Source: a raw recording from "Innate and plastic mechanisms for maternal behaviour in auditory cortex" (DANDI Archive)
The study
The authors ask how much of the auditory cortex's sensitivity to pup distress calls is innate in female mice, and how experience with pups and oxytocin shape it. They image calcium in auditory cortex neurons while playing pure tones, recorded pup calls, or calls morphed to be faster or slower.

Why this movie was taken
It is one of many raw recordings, not chosen for what it shows, and may be uneventful. It shows auditory cortex in vivo in virgin female OXTHALO-10 (C57BL/6), 24 h after her first pup retrieval. Earlier, while she was co-housed with a mother and litter, slowed calls were played while her oxytocin neurons were inhibited with halorhodopsin. During this recording, pure tones in half-octave steps were played; sound times are not stored. Neurons express synapsin-driven GCaMP6f, brighter as calcium rises with firing. One grey panel, a 59.14 s excerpt (232 frames, about 3.9 per second; raw frames 495-728 of 1450). Each frame is a running mean of 3 frames (0.8 s), lightly smoothed, with fixed contrast (gamma 0.7) and enlarged 1.5-fold, so brief changes are blurred. Motion and bleaching are not corrected. Scale is not recorded; the picture may be rotated or mirrored.

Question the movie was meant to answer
Do neurons in this field change their calcium signal while tones are played, and if so which ones and when?

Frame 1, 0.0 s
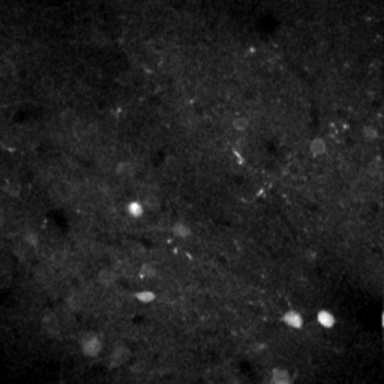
This is a patch of auditory cortex in a living mouse, where neurons, their dendrites and axons form a dense neuropil threaded by blood vessels. Tone-evoked input arrives largely from the auditory thalamus and is reshaped by local excitation and inhibition. When a neuron fires, voltage-gated channels admit calcium, which binds GCaMP6f and raises its fluorescence within tens to hundreds of milliseconds; the signal then decays over roughly a second as calcium is cleared. Each neuron typically prefers certain frequencies, so half-octave tones should recruit different cells, often sparsely and unreliably.

At this moment most visible neurons look quiet: several somata are barely brighter than the neuropil, a few with a faint rim and dimmer centre, as expected when GCaMP stays in the cytoplasm around an unlabelled nucleus. A handful of compact somata, including a neighbouring pair beside a dark, probably vascular, area, are far brighter and filled throughout. They could be firing, but steady high expression, GCaMP entering the nucleus, or poor calcium handling would look the same in one frame. Short bright segments and puncta are probably dendrites or axons crossing the focal plane. Only rises and falls from each cell's own baseline will separate activity from expression, and without sound times none can be tied to a particular tone.

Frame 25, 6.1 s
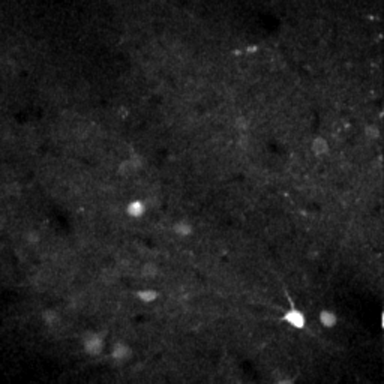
The neurons are firing at different moments rather than as one population. The clearest case is one of the bright pair: its soma starts to brighten at about 4 s, its dendrites light up by 5 s, and at 6 s the soma is brighter still while the dendrites fade. This fits a burst of spikes back-propagating into the dendrites, where a high surface-to-volume ratio lets calcium rise and clear faster than in the soma, though synaptic input could add to the dendritic signal.

Its partner falls by about half, so its initial brightness was probably partly calcium left from earlier firing. The isolated round soma dims until 1.5 s, then more than doubles by 2.3 s and stays near saturation until about 5.6 s before falling, so it probably fired strongly. These cells are therefore active, not merely high expressors.

Briefer events occur elsewhere: two separate lower-left somata brighten with their dendrites at 1–2 s, then a dim soma near the pair at 2 s and a branched arbor at 4–5 s. Staggered firing could reflect different tone preferences or spontaneous activity.

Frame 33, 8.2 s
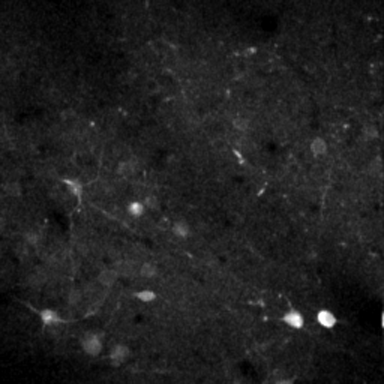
Several neurons now become active almost together, so the staggered firing described earlier is not the whole picture. Between about 7.4 and 8 s, the partner in the bright pair rises sharply within an unchanged outline. Over the same period a lower-left soma and its dendrites light up, a branched cell further up on the left reveals long thin processes, and short neurite segments brighten mid-field and above. Most other somata stay flat, so this is a sparse subset. Shared thalamic or local excitatory drive, from a tone or from a spontaneous cortical event, could recruit them within one averaging window, though their exact order is blurred. The field also shifts slightly, so a small focus change may add to the appearance of the thin processes, but it explains the partner's rise poorly.

The first cell of the pair is meanwhile dimming, and its main dendrite has faded further, probably as calcium is cleared after its burst. The pair's opposite changes do not by themselves imply inhibition between them.

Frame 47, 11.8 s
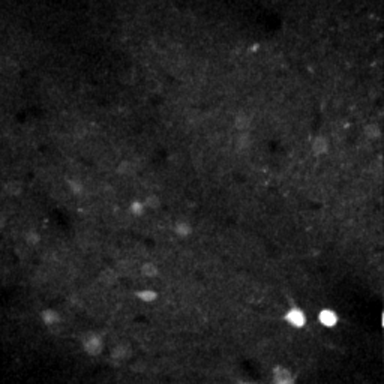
The shared event has ended, and firing passes to other neurons. The lower-left soma, the branched cell and the mid-field neurite segments fade between 8.7 and 10 s, as calcium is pumped out or buffered. Focus wobbles meanwhile, but at 10.5 s a thin process on the right is visible again while the branched cell's arbor is not, so its fading is probably real.

At 9.5–10 s, fine processes around a faint mid-upper soma appear briefly, though a focal shift could contribute. By 10 s, a neuron at the lower edge lights up in soma and dendrites; its dendrites then fade while its soma remains raised.

The first cell of the pair starts a second burst by about 10.5–10.8 s: its long dendrites are brightest near 11 s and mostly gone by 11.8 s, while the soma keeps brightening. Repeating that sequence supports back-propagating spikes. Its partner stays near display saturation, hiding further firing. Whether tones drove these bursts remains unknown.

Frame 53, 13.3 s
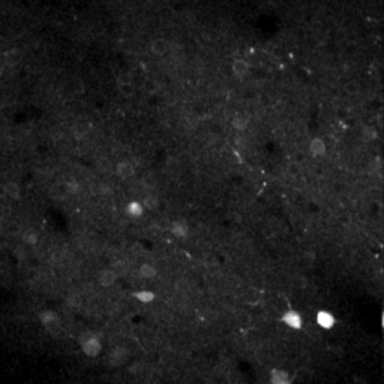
Calcium probably rises in scattered neurites, but a change of focus makes this harder to read. Between 12.0 and 12.5 s, beaded segments brighten mid-field, in the upper field and left of the bright pair, while several dim somata sharpen into rings, showing that the tissue has moved relative to the imaging plane. Even so, the two puncta left of the pair peak near 12.5 s and fade by 13.3 s while the rings remain sharp, which favours a brief calcium rise. These could be dendrites or varicose axons of cells outside this plane. The 8 s neurite brightening may likewise have been partly focal.

The round soma left of centre dims during the shift and recovers by about 13.3 s to little more than its brightness at 10 s, so this is mostly refocusing rather than a burst. The first cell of the pair dims as calcium is cleared after its second burst; its thin dendrite looks crisper, probably from focus rather than new spikes. Its partner remains too saturated to judge.

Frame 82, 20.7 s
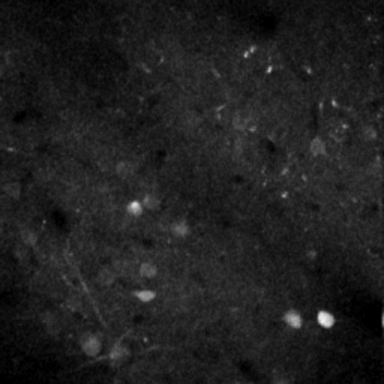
The busiest neurons quieten while other cells take over. The first cell of the bright pair dims from 13.3 to 20.7 s, apart from a short rise near 16 s that coincides with a focal shift, and its dendrite fades from view. This decline is slower than GCaMP6f decay after a brief spike train, so firing probably tapered off or this cell clears calcium slowly. Its partner finally drops below saturation by 19.5 s, probably also as calcium falls. The lower-edge neuron fades too.

Around 14.6 s, long branching processes beside a dark vessel on the upper right light up together, then fade by 16.9 s, fitting a calcium rise through one arbor. The ring-shaped soma just above the spindle-shaped one then nearly triples in brightness between 16.6 and 17.4 s around its dimmer nucleus and decays over the next few seconds, while the spindle-shaped soma changes little. This is probably a spike burst in one cell, and focus cannot explain it.

By 20.7 s, a lower-left soma and several converging dendrites appear, probably from a new burst. Without sound times, none of these events can be called tone-evoked.

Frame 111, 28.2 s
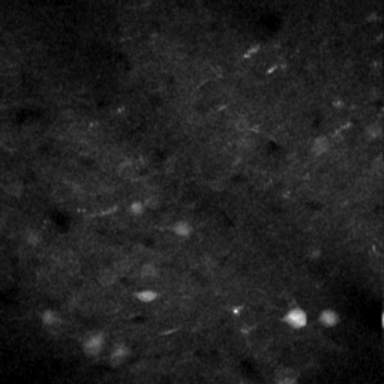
Several neurons fire in turn, ending with the first cell of the bright pair. The lower-left soma and its converging dendrites brighten further to about 22 s; the dendrites then fade by 24.6 s while the soma declines more slowly, which strengthens the case for a burst. The round soma, and a punctum with a fine process to its upper left, rise together at about 22.5–24 s, although the round soma was recovering from a focal dip. The lower-edge neuron rises in two steps, near 23 and 25 s.

From about 25.6 s, the first cell of the pair brightens, with several dendrites lit by 26.1–26.6 s. At 28.2 s the dendrites have mostly faded while the soma remains bright, its third dendrite-before-soma decay, as expected from back-propagating spikes and faster dendritic clearance. A lower-left soma follows within about half a second, its fine dendrites lit by 26.6 s, so the two may share input, though chance overlap is possible.

The partner keeps dimming without a visible burst, probably still clearing calcium. A punctum near the pair flares from 27.4 s as focus begins to shift. It was absent during the larger shift near 7 s, so a calcium rise probably contributes.

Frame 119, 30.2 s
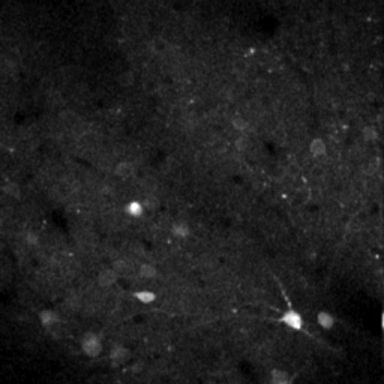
Two separated neurons now fire in close succession. The round soma dims during a focal shift at about 28.5 s, then rises sharply from 29.2 s to near saturation by 30 s. Refocusing can account for the first part of this rise, but it ends about two and a half times brighter than before the shift, while its dim neighbours stay flat or fade, so this is probably a burst of spikes. No dendrites light up with it; they may lie outside this plane.

The first cell of the bright pair, its soma still loaded with calcium, then probably bursts again: between 29.4 and 30.2 s several dendrites brighten, one visibly beaded. The tissue returned to sharper focus by about 29.2 s, which may help reveal them, but most of their brightening comes afterwards. The beading could be dendritic varicosities, as in some interneurons, but does not identify the cell type.

The two onsets are staggered by roughly half a second, giving little evidence for one shared input. The partner shows no new burst. The punctum near the pair is still above its starting level at 30.2 s, after focus has returned, and keeps fading, so a calcium transient in a thin process fits better than displacement alone.

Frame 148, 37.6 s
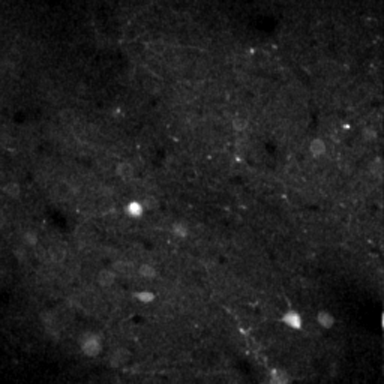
Calcium moves from one bursting neuron to separate fine processes and then to the lower-edge cell, so activity remains sparse and staggered. The dendrites of the first cell of the bright pair are brightest near 31 s, revealing long, thin processes, and its soma near 31.7 s; the processes largely fade by 32.8 s while the soma stays bright, then dims. This again fits back-propagating spikes with faster dendritic clearance. Its partner shows no new burst.

The round soma dips during a focal shift near 31.7 s, then exceeds its earlier level by 33.5 s, probably from renewed firing. A long process and punctum above it on the left light up at the same time, as they did near 23–24 s, then fade by 36.4 s. They stayed dark during its 29–30 s rise, however, so they need not belong to that cell.

The lower-edge neuron fires next: its soma rises severalfold from 35.6 to 36.6 s with a forked dendrite lit by 36.4 s, and a beaded strand leading toward it brightens to 37.6 s. The strand's branch point was already lit at 32.8 s without the soma, so it may belong to another cell. A tone link remains untestable.

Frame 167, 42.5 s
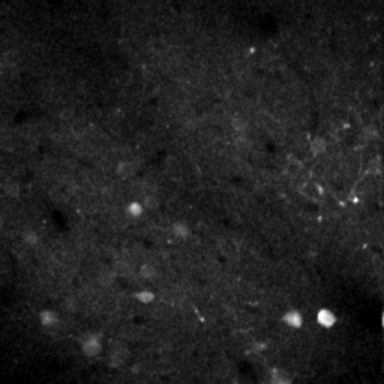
The partner in the bright pair fires again, ending its long quiet decline. It is still dim at 39.9 s, rises from 40.2 s and peaks at about 41.7 s, roughly fivefold brighter, showing that its earlier fading left it able to respond. Its rim is as bright as its centre from 40.4 to 41.2 s and the soma looks more filled by 42 s. Nuclear signal lagging cytoplasmic calcium would explain this, since the filling begins before the focus shift at 42.5 s.

A branched process above the pair starts with it and strengthens to about 42 s. A faint segment between them hints that it is the partner's dendrite, but shared input to another cell would look similar. By 42.5 s that process fades while more branches appear nearby, partly from changing focus.

Earlier, two other neurons fire. A faint star-shaped cell in the upper left lights up with several dendrites around 38.1 s, and they fade by 38.9 s. A lower-left neuron then bursts: its dendrites are lit by 38.4–39.2 s and fade by 39.9 s, while its soma peaks at 39.7 s. The round soma and first cell of the pair dim, probably clearing calcium. No tone can be assigned.

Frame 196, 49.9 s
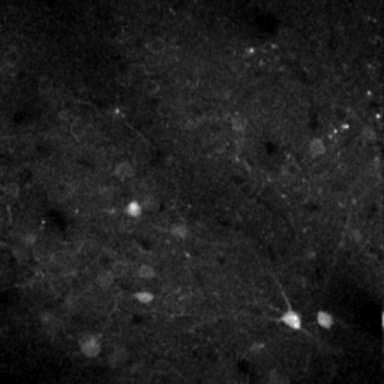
The first cell of the bright pair ends a quiet spell that held through this interval by firing strongly again. Its soma is dim and its dendrites barely visible through 48.6 s; the soma starts to rise at about 49.2 s and has doubled by 49.9 s, when several long dendrites light up around it. Dim somata nearby look similarly sharp at 48.6 s, so refocusing alone cannot explain this. Soma and dendrites are caught together, probably early in a burst of back-propagating spikes.

Its partner declines steadily over some ten seconds, consistent with slow calcium clearance after its 41 s burst. The branched process above behaves differently: its bright points fade by 44 s, then return at 45.3–45.6 s as bright as before, while the partner does not rise again. A change of plane could contribute, but spikes spreading from the partner do not account for the second peak, so local input or another cell is more likely.

The round soma brightens at about 43.3–43.8 s, dims by 46.1 s and brightens again by 47.1 s, perhaps firing twice, although it is sensitive to focus. A small profile below the pair peaks at 47.1 s and a mid-field neurite at 48.4–48.6 s; both then fade. Fine processes on the left appear with the final burst, but no tone can be assigned.

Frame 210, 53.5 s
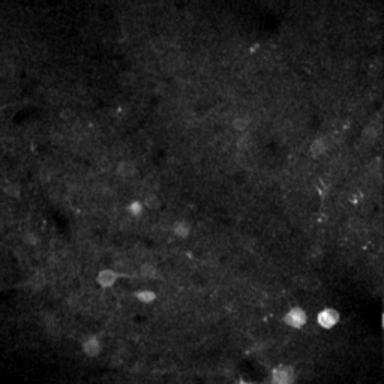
Activity passes from the first cell of the bright pair through several other neurons and back to its partner. The first cell's dendrites stay lit to 50.4 s, then fade from 51.2 s while its soma dims more slowly, completing the dendrite-before-soma decay expected after back-propagating spikes.

As they fade, the lower-edge neuron fires: its soma and branching dendrites brighten at 51.2–51.7 s, and the dendrites dim by 52.2 s. A forked mid-field process peaks at 51.7 s and soon fades, probably a dendrite of a cell outside this plane.

The branched process above the pair, last active with the partner at 41 s and alone at 45 s, starts to light by about 52 s. The partner's soma follows only from 52.7 s and doubles by 53.2 s, so the process is not simply carrying the partner's spikes. Over the same half-second a previously faint lower-left soma brightens about fourfold, with a bright rim and one thick process, as calcium-bound GCaMP in the cytoplasm surrounds a dimmer nucleus. Both cells probably fired, perhaps from shared drive. These rises began before the clear focal shift at 53.5 s, which enlarges both paired somata and exaggerates the partner's rise. No tone can be assigned.

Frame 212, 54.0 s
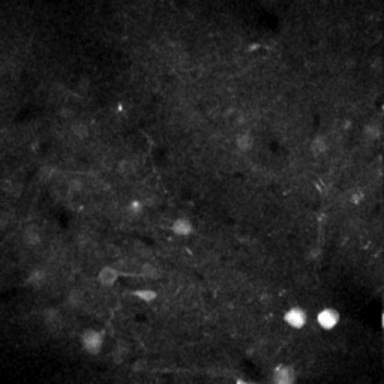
The tissue is now moving through the imaging plane, so new firing is hard to separate from a change of view. Both paired somata reach saturation by 54 s in nearly fixed outlines. The partner's rise began before the displacement, at about 52.7 s, so continued spiking is likely in it. The first cell brightens only from 53.8 s, together with other somata that are sensitive to focus and without lit dendrites, unlike its earlier bursts, so a plane cutting deeper through a calcium-loaded soma explains it better.

Other cells change in opposite directions, which favours displacement: the round soma left of centre shrinks to a compact spot, while its neighbour to the lower right and the larger lower-left soma brighten and show short processes. Neurites on the right appear as parallel copies, as expected if the tissue moved during averaging.

The rimmed lower-left soma dims while its thick process persists, the reverse of the usual dendrite-first decay, so this fall may be partly focal, although its earlier rise was not. Neither shared drive nor a tone response can be inferred from this interval.

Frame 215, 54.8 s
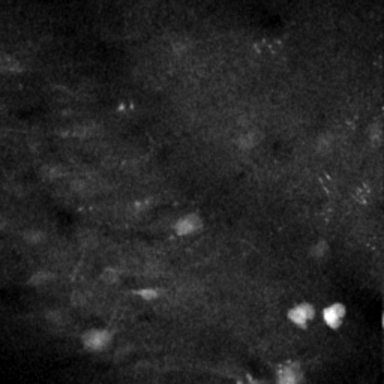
The brain is being displaced beneath the microscope, probably by a body movement or a change in posture, and no neuron can be shown to start firing. The paired somata stay compact and saturated to 54.3 s, then by 54.8 s both take on similar lobed outlines. Living somata do not reshape this way within half a second, so the lobes are most likely offset copies averaged together. A single punctum in the upper left doubles at the same time, and neurites on the right and near the top break into repeated spots.

Both paired somata look dimmer at their edges, but this spreading of signal cannot be read as calcium clearance. Their cores remain bright, so both cells probably still hold high calcium, and no dendrites light up to indicate a new burst. The rimmed lower-left soma keeps dimming, having lost more than half of its 53.2 s rise by 54.5 s. Calcium clearance after a short burst would do this, with the growing blur adding to it, and its thick process now fades as well. Any tone response here would be masked.

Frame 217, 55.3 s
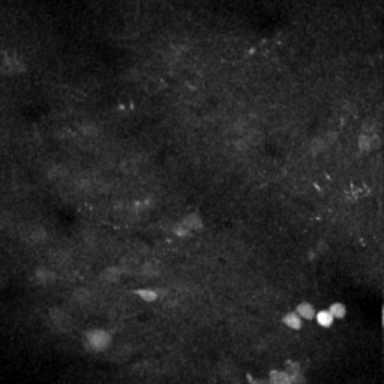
The brain jumps sideways by about one cell body, and the bright pair still shows no identifiable new firing. By 55.3 s each soma of the pair has separated into two discs, offset in the same direction by nearly the same amount. The round soma's neighbour and a faint soma above the pair split the same way. Two neurons cannot become four in half a second, so these are old and new positions averaged together, which confirms the earlier reading of the lobes.

The discs' lower brightness is expected when one cell's signal is shared between positions, so it does not show calcium clearance. Both cells probably still hold high calcium.

The spindle-shaped soma and the larger lower-left soma do not split. They may cross the plane in only some of the averaged frames, so depth probably changed too. The thin process above the larger lower-left soma fades by 55.3 s, probably for that reason. A body movement is the likely cause. In other mice, loud enough tones themselves trigger brief twitches, and locomotion suppresses tone responses (PMC13326863), but neither can be judged here.

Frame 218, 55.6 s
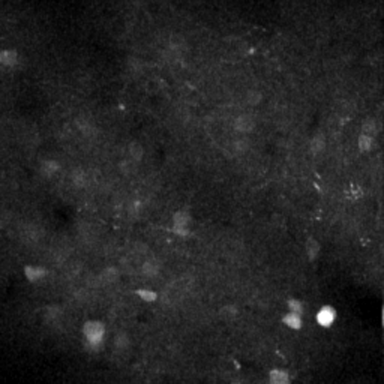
The brain is still shifting beneath the microscope, and no neuron can be shown to start firing. In the bright pair, the cell nearer the dark vascular area fuses back into one saturated disc, while the other keeps its original outline with a smaller, dimmer body now directly above it. The fused disc is probably overlapping views of a soma that had held its calcium, which supports the earlier view that its dimmer copies did not mean calcium clearance.

Neurites above the pair repeat one above another rather than diagonally, so the brain has moved to yet another position. The paired cells no longer show matching offsets, however, so the small body could be a distorted copy or another soma entering the plane.

Faint somata near the left edge and in the upper field gain clearer outlines together, without visible dendritic events, as expected from a change in depth. A simultaneous tone response cannot be excluded, but it would be hidden.

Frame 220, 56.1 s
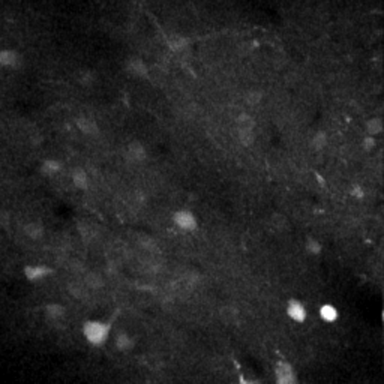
The brain is settling into a new position beneath the microscope, and both cells of the bright pair still hold high calcium. The cell farther from the dark vascular area passes from two stacked bodies, through overlapping ones at 55.8 s, to one compact soma at 56.1 s. The small upper body at 55.6 s was therefore probably this cell's new position, not another neuron. The round soma's neighbour and several neurites on the right also resolve from copies into single profiles. The pair's recovered brightness needs no new spikes, and no dendrites light up around either cell.

The tissue has also moved in depth: the spindle-shaped soma nearly vanishes within half a second, too fast and complete for calcium clearance alone, the round soma is lost from view, and fine processes and a faint soma appear in the upper field. The larger lower-left soma brightens along with one process. It and the round soma's neighbour more than double together, as they also did near 54 s, so the new plane is the likelier cause. Processes at the lower edge brighten as well. No tone response can be claimed.

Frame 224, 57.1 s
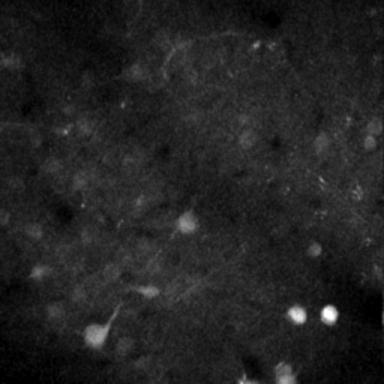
The brain has largely stopped moving sideways, but it is probably still drifting in depth, so cells enter and leave the plane without clear evidence of new firing. Cell bodies keep nearly the same positions while several near the left edge fade. In the upper field, one straight process disappears as an arched one becomes traceable further.

A spindle-shaped soma on the lower left gradually emerges with a tapering process between 56.3 and 57.1 s, on a faint streak already there. It is probably the cell lost at 56.1 s returning to the plane, though a calcium rise could contribute. The larger lower-left soma dims slightly while its thick process lengthens and sharpens, which favours refocusing over a burst. Thin processes also appear beside the round soma's neighbour without its body brightening, and the round soma itself is still out of view.

Both paired somata remain bright without lit dendrites. The one farther from the vessel dims slightly by 57.1 s, perhaps as calcium begins to clear, but the plane is not steady enough to tell.

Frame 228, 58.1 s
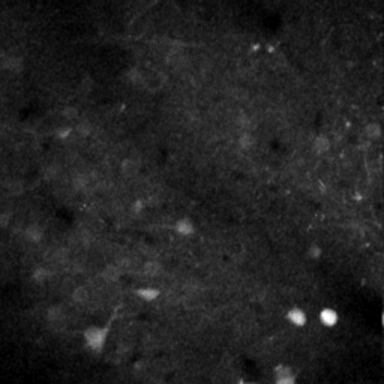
The brain keeps drifting slowly in depth, so the plane passes through different parts of the same neurons and no new burst can be identified. The round soma's neighbour shows this best: by 57.6 s its upward and lower-left processes are fading as a thin horizontal one emerges on its left, and its body then looks smaller and dimmer. Calcium clearance could add to the dimming but would not swap one process for another.

The spindle-shaped soma loses its taper and becomes a brighter wedge by 57.9 s, nearing its brightness before the movement, while the larger lower-left soma turns angular and dims as its thick process narrows and appears to fork. The arched upper-field process disappears after 57.3 s, and a straight one is visible by 58.1 s. Such opposite changes favour tissue still relaxing toward its earlier plane, though a calcium rise in the straight process is possible.

Both paired somata stay bright without lit dendrites. The one farther from the vessel shows no sustained decline, so clearance there remains unsupported.

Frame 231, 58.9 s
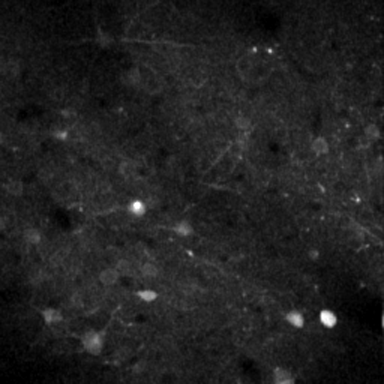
Several neurons probably fire as the tissue returns close to its earlier plane. The clearest is the round soma left of centre, lost from view since the movement: it is faint at 58.1 s, brighter by 58.4 s and near saturation by 58.6–58.9 s, with a thin process on its left. Its brightest part is off-centre, so re-entry into the plane contributes, but it becomes well brighter than just before the movement, while its neighbour and the spindle-shaped soma settle near their earlier levels. New calcium is therefore likely.

A faint upper-left soma with long straight processes lights up too. It is the star-shaped cell that flashed at 38 s in steady focus and is otherwise almost invisible here, which favours firing. The lower-left neuron that burst near 39 s also brightens about threefold with fine dendrites, and a mid-field neurite appears. These overlapping rises could share one drive, but part of them is refocusing.

Other faint somata on the lower left merely sharpen into discs and rings. The paired cell farther from the vessel dims and tapers, through clearance, defocus or both; its neighbour stays bright. None of these changes can be tied to a tone.

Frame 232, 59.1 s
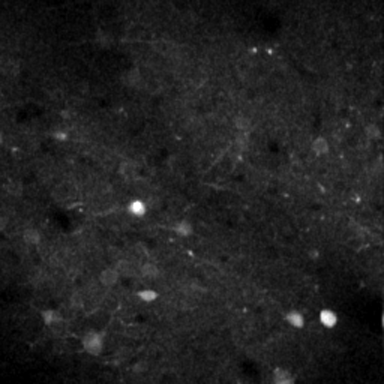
The round soma carries on the rise that began at about 58.4 s. Its near-saturated part, off-centre at 58.9 s, now fills most of the cell body within almost the same outline, about twice as bright as just before the movement, while its neighbour and the spindle-shaped cell barely change. This strengthens the case for a burst of spikes raising calcium through the soma. Its leftward process does not brighten further, however, and some of the rise is still the cell re-entering the plane.

The star-shaped upper-left soma and its long straight processes begin to fade together. Calcium clearance after a brief burst could do this, and so could residual drift in depth. The lower-left neuron with fine dendrites has stopped rising. The larger lower-left soma's process and a right-hand neurite weaken too, and a short process beside a dark, probably vascular, gap becomes clearer.

The bright pair shows no new burst. Overall, the recording shows sparse, mostly staggered firing, but its relation to the tones remains unknown.

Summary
In this auditory cortex, a neuron's spikes admit calcium, which GCaMP6f reports before the cell clears it. Synaptic drive reaches each cell through its dendrites, and spikes can spread back into them.

Firing was sparse and mostly staggered. The first cell of the bright pair, farther from the vessel, burst at about 4–6, 11, 26, 30–31.5 and 49–50 s. Its dendrites usually dimmed before its soma, fitting back-propagating spikes and faster dendritic clearance. Its partner rose at 7.4–8 s, near 41 s and from 52.7 s, declining slowly after the first two. The round soma left of centre rose at about 2 and 29–30 s. One lower-left neuron fired at about 1, 8, 26 and 39 s, the lower-edge cell fired repeatedly, and a ring-shaped soma fired once at 17 s. The 7.4–8 s event recruited several cells almost together.

From 53.5 s the brain moved, probably with the animal's body, then resettled close to its starting position by 59.1 s. As it did, the round soma rose to about twice its brightness before the movement, and two other neurons and a neurite brightened with it, probably from firing as well as refocusing.

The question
Partly answered. Neurons clearly changed their calcium during the tone session. The strongest evidence is the first cell of the pair, dim with barely visible dendrites at 48.6 s but bright with several lit dendrites at 49.9 s, while nearby somata stayed similarly sharp. The partner (7.4–8 and 40.2–41.7 s), the round soma (29.2–30 s), the ring-shaped soma (16.6–17.4 s) and the lower-left cell with converging dendrites (20.7–24.6 s) also changed. The round soma's smaller dips and recoveries, such as at 12–13 s, followed focal shifts. Several other somata, including the spindle-shaped one, showed no convincing change before the movement.

Whether tones caused any of this is not answered: sound times are missing, so spontaneous firing fits equally well. Changes after 53.5 s are largely confounded by movement.

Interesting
1. Both paired cells lose calcium signal slowly, with time constants of roughly 8–15 s, against about 1–4 s in several cells that fired briefly. They differ mainly in how often they burst. The slow decline is fairly sure, the cause is not: it could be tapering firing, slow clearance or GCaMP overexpression. In cultured neurons, GCaMP that accumulates in the nucleus accompanies disturbed calcium handling (PMC5904127). Cell-attached recording with imaging, plus a nuclear marker, would separate these.

2. Dendritic and somatic calcium did not always agree. The first cell's dendrites lit up widely with its bursts, as back-propagating spikes would do. The branched process above the pair rose with the partner at 41 s, peaked again at 45 s without it, and led it by almost a second at 52 s. It may receive local input or belong to another cell; its identity is a guess. Faster imaging through depth, with somatic recording, would test this.

3. Two cells brightened at about 53 s, just before the clear displacement. They may carry movement- or arousal-related drive, and tones can themselves trigger twitches in other mice (PMC13326863), but one coincidence, blurred by averaging, makes this a guess. Treadmill or video tracking, a structural reference dye, sound times and many movement bouts without sound could test it.

